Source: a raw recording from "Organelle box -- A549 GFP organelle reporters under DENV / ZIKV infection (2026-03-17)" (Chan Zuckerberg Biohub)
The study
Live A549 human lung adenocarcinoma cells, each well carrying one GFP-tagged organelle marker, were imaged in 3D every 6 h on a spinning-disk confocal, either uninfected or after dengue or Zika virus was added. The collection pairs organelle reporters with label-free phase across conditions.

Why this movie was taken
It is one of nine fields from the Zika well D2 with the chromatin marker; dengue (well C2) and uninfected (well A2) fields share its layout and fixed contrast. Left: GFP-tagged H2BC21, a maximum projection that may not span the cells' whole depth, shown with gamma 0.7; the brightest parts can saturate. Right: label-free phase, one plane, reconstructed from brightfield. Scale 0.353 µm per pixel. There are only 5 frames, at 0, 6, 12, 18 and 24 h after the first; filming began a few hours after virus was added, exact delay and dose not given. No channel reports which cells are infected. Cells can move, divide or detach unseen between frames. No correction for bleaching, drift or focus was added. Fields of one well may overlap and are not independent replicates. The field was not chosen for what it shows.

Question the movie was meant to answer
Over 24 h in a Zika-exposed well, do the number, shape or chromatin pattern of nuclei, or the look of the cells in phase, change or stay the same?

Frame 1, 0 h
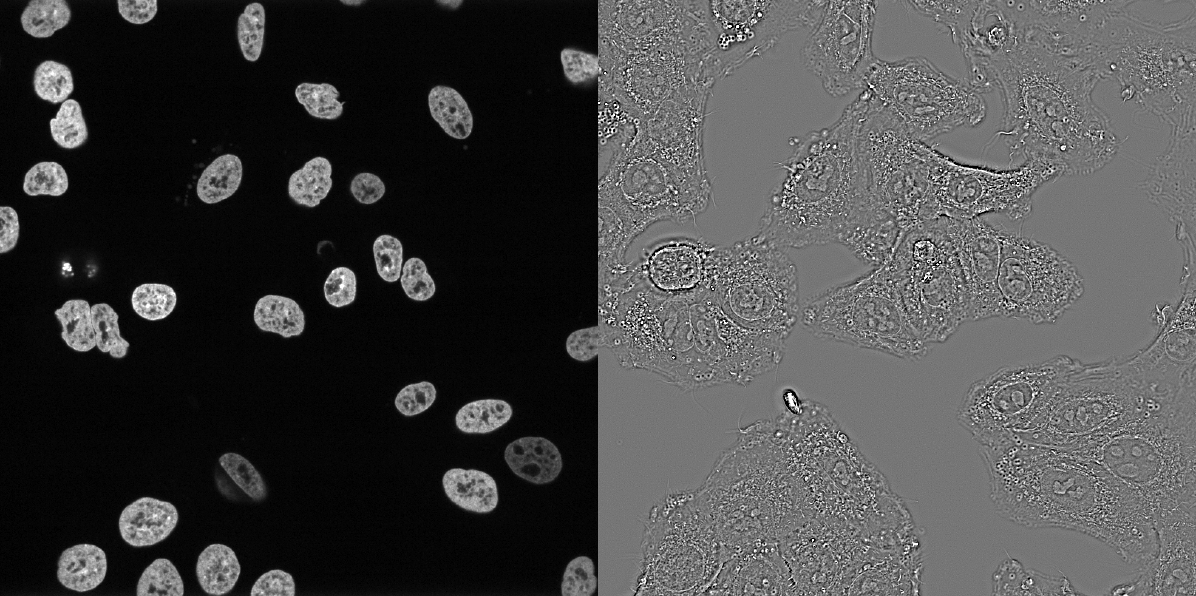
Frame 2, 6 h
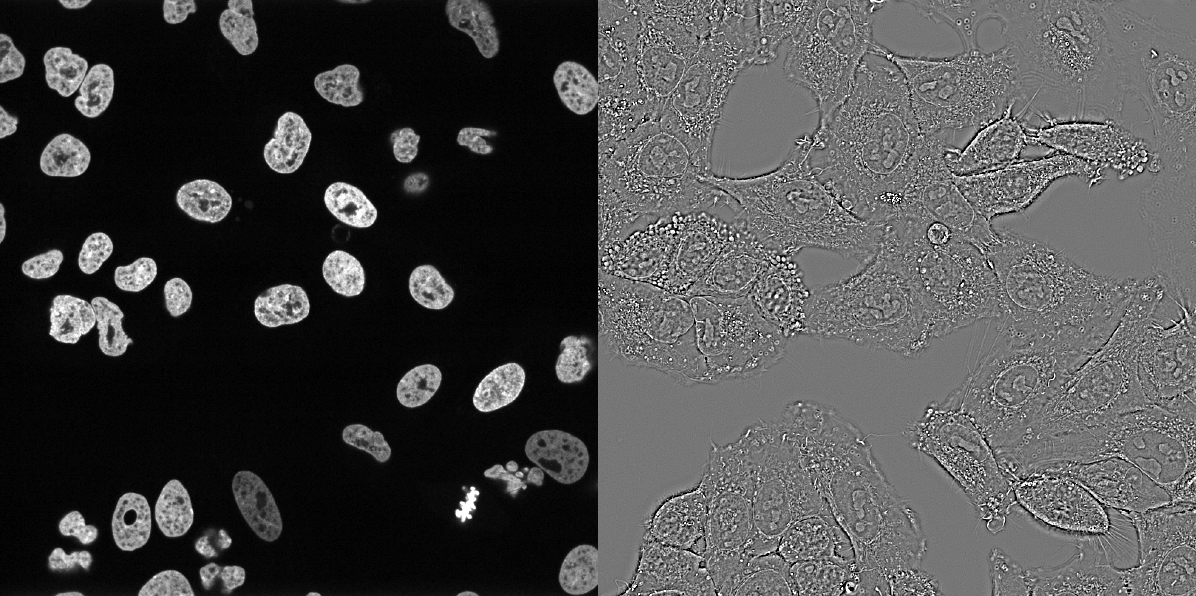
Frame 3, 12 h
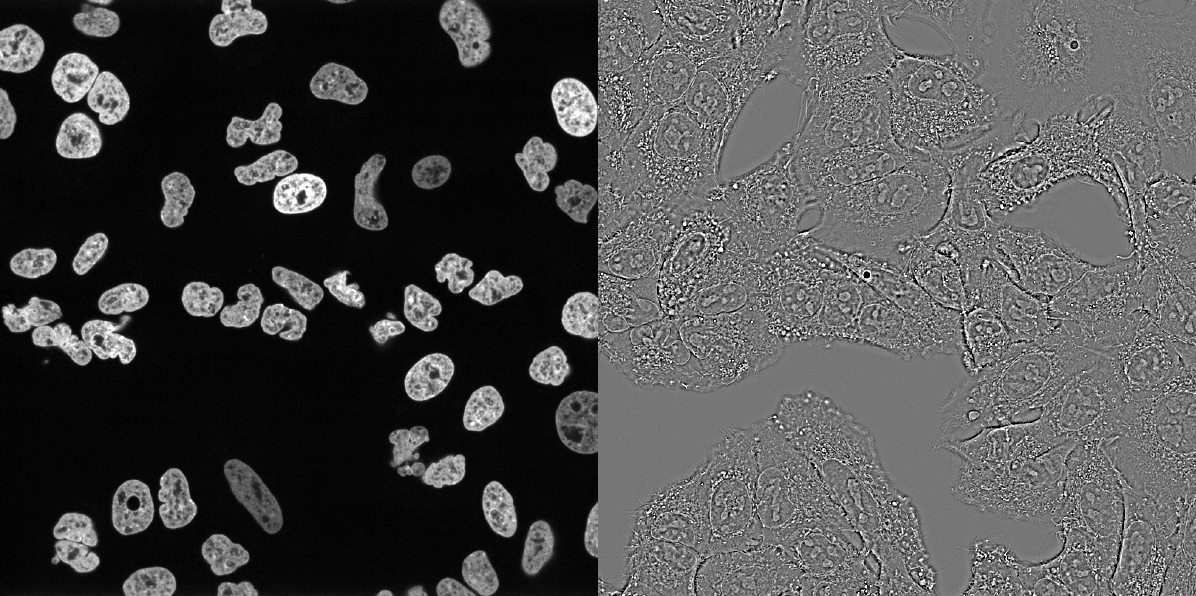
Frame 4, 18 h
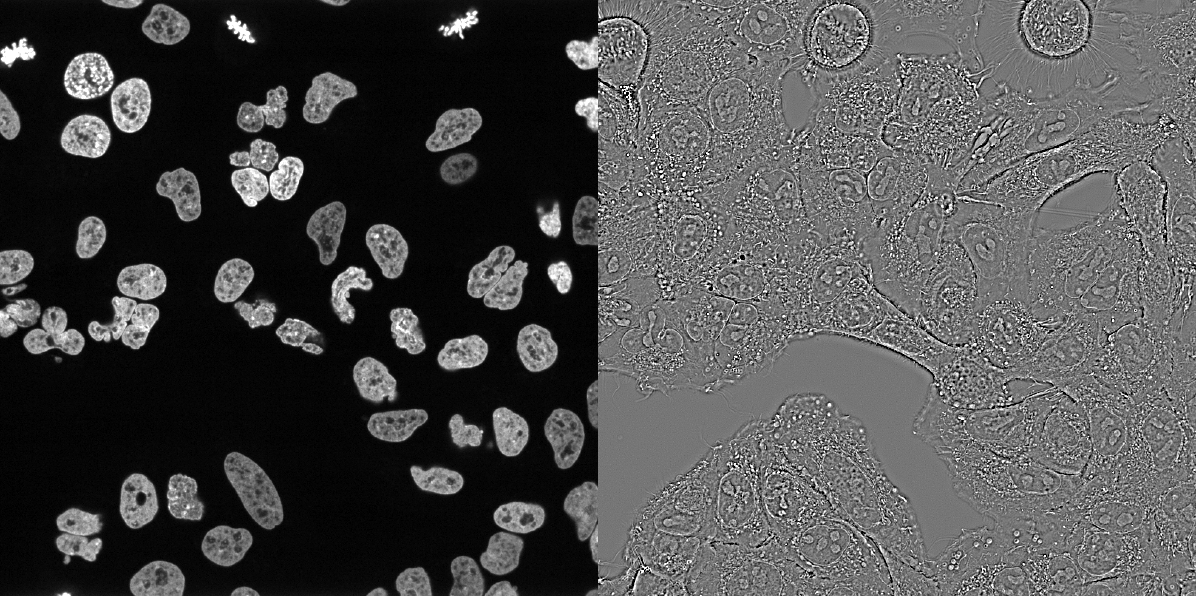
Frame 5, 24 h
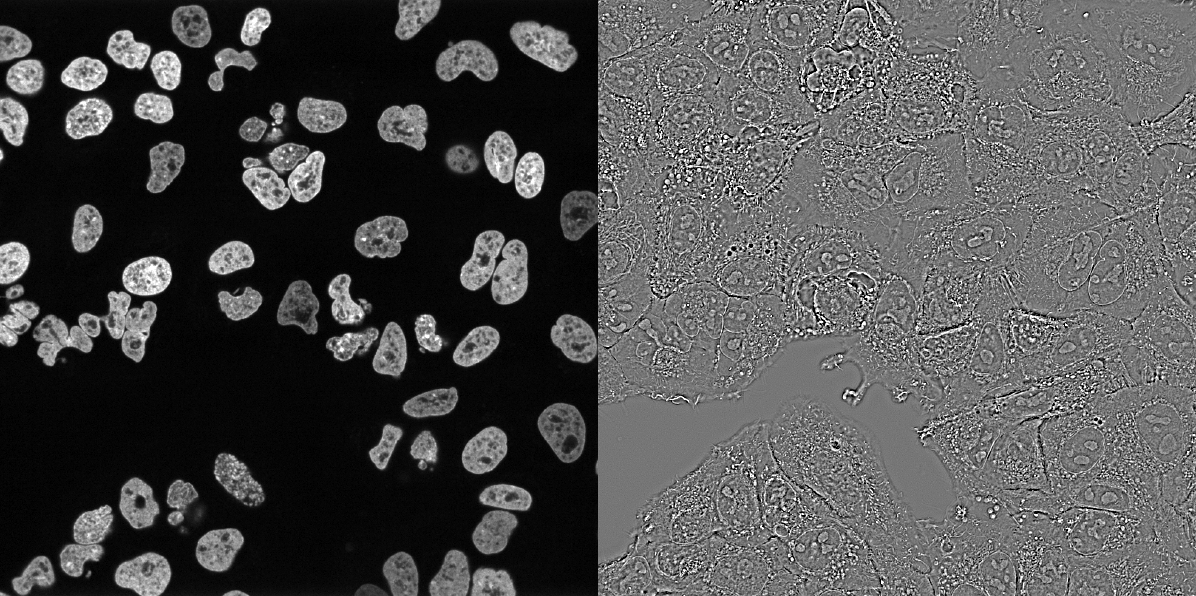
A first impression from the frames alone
Slow stepwise nuclear break-up over about 12 h, too slow for classical apoptosis. A bean-shaped nucleus lies here at 6 h. At 12 h the site holds a three-pronged nucleus with narrow bridges and a long constricted neighbour. At 18 h there are linked or touching lobes, and at 24 h separate small bodies, one with a dense spot. The neighbour becomes speckled with a small satellite. Lobes at 12 and 18 h still have fine texture. Apoptotic karyorrhexis usually finishes within a few hours, so if this is one lineage, a slow envelope or mitotic-exit defect followed by late condensation fits better. The two neighbours could be sisters that share the defect. Identity across the 6 h gaps is inferred from position.

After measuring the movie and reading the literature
Two misshapen neighbouring nuclei break up over hours
In one place in a Zika-exposed well, two misshapen neighbouring nuclei, possibly sisters from one faulty division, looked normal in texture at first and became clumped and broken into pieces over the next 12 hours, a pattern already known after faulty division and not shown here to be caused by the virus.

What could not be tested comes first: no frame shows a mitosis here, and there is no caspase, lamin or infection reporter. The claim kept is about two nuclei at one site.

At 6 h the site holds one large nucleus, second highest of 32 in histone signal. At 12 h two nuclei are there instead, one three-pronged and one constricted, with 685 and 619 units against 1074 before. A division gone wrong between 6 and 12 h would explain this, making the bean the mother and not the first stage of break-up. However, the equal signal of the pair is weak support, since 8 of 27 neighbouring pairs match as well.

The later steps are clearer. In 2 of 2 nuclei the texture is ordinary at 12 h and speckled at 18 and 24 h, while the adjacent bright nucleus stays smooth. The three-pronged one is three lobes at 18 h and separate small bodies at 24 h, with half its 12 h signal against a tenth lost in the field median. The other is a speckled body with a small satellite. Phase shows flat, attached cells, although a blebbing cell just above is plain. Lobing thus precedes clumping. The speed of each clumping step is unknown, so "too slow for apoptosis" applies only to the visible sequence. The projection could hide thin bridges, so lobe separation is apparent, not proven.

Other nuclei in the field pull both ways. One near (177,500) is indented at 12 h, speckled at 18 h and two bodies at 24 h without a visible lobed sister, which favours break-up without a faulty division. At least two lobed nuclei at lower left persist uncondensed.

Small lobes are more frequent at 24 h here (13/59) and in one other Zika field (12/75) than in a third Zika field (2/56), one dengue field (4/69) or two uninfected fields (3/50, 1/44). All Zika fields share one well, the main field already has 3/25 at 0 h, and uninfected fields reach 4/24 at 0 h and, in a dim frame, 8/31. A viral cause is untested.

The nearest paper opened is PMC2851613: multinucleated HeLa progeny of multipolar mitoses are prone to apoptosis. PMC5180086 reports abnormal mitosis and progeny death in Zika-infected neural progenitors. PMC7349056 found wild-type A549 resistant to Zika-induced death for days. What remains is one further instance of a known kind. Imaging every few minutes with lamin and caspase reporters, then a Zika stain, would decide between faulty division, interphase break-up and apoptosis.

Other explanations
1. Interphase break-up by envelope or cytoskeletal force, without a faulty mitosis: about 20%. For: the second nucleus near (177,500), changing lobe shapes. Against: here one large nucleus is followed by two.
2. Ordinary apoptosis of two already lobed cells, fast but sampled sparsely: about 17%. For: clumped chromatin, small bodies, dense spot. Against: speckling spans 18 and 24 h in S; no rounding or blebbing in phase at either time.
3. Different cells at different frames: about 10%. For: 6 h gaps, crowding, weak pair match. Against: steady positions beside the bright pair and its apparent mother.
4. Projection or focus artefact: about 3%. Could hide bridges and reduce signal; does not explain speckling with sharp neighbours.
Whether Zika caused it is a separate question: cannot tell. All Zika fields share one well and one of three shows no excess of small lobes.

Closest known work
Nearest: PMC2851613, passages read. HeLa H2B-GFP time-lapse under low hydroxyurea; multipolar mitoses give multinucleated cells tightly linked to later apoptosis; buds also arise in interphase, and few appear to become micronuclei. Same: abnormal nuclei, later breakdown. Differs: cell line, drug, no virus, denser imaging. Left as new: only an instance in A549 in a Zika-exposed well.
PMC5180086, passages read: Zika-infected human neural progenitors with H2B-mCherry, every 10 min from 24-72 h; more abnormal mitoses than mock, and death in interphase after division (Fig. 6 caption; figure not seen). Differs: cell type, later times, controls.
PMC5303270, passages read: Zika raises supernumerary centriolar foci and multipolar spindles in HeLa and other lines; fixed cells, not A549.
PMC7502055, passages read: micronucleated HeLa H2B-GFP cells followed up to 96 h; raised death. Etoposide, no virus.
PMC7349056, passages read: wild-type A549 kept confluency for 6 days after low-dose Zika, with a 2-fold caspase-3/7 rise at 4 days.
PMC2289843 and PMC13325660, abstracts only: spontaneous multipolar mitosis in cancer cells.

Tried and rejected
Signal match as proof of sisterhood: tested against neighbours, 8 of 27 pairs match as well (133 of 780 of all pairs), so it is not used as strong evidence. Automatic splitting failed for S and the bright pair at 18-24 h; a valley-based split is still imperfect at 24 h. S ranks at 18 and 24 h in a check were discarded because S merged with the bright pair, and replaced by hand ellipses, which are not blinded. Simple low-solidity counts at 24 h (3/29 main, 6/40 ZIKV_6, 1/36 ZIKV_1, 0/38 DENV_4, 0/31 and 0/25 uninfected) miss clusters. Against a Zika link in the small-lobe count: the main field is already 3/25 at 0 h, uninfected_4 is 4/24 at 0 h and uninfected_6 is 8/31 at 6 h, though that frame is dim. Spotted nuclei occur in all conditions.

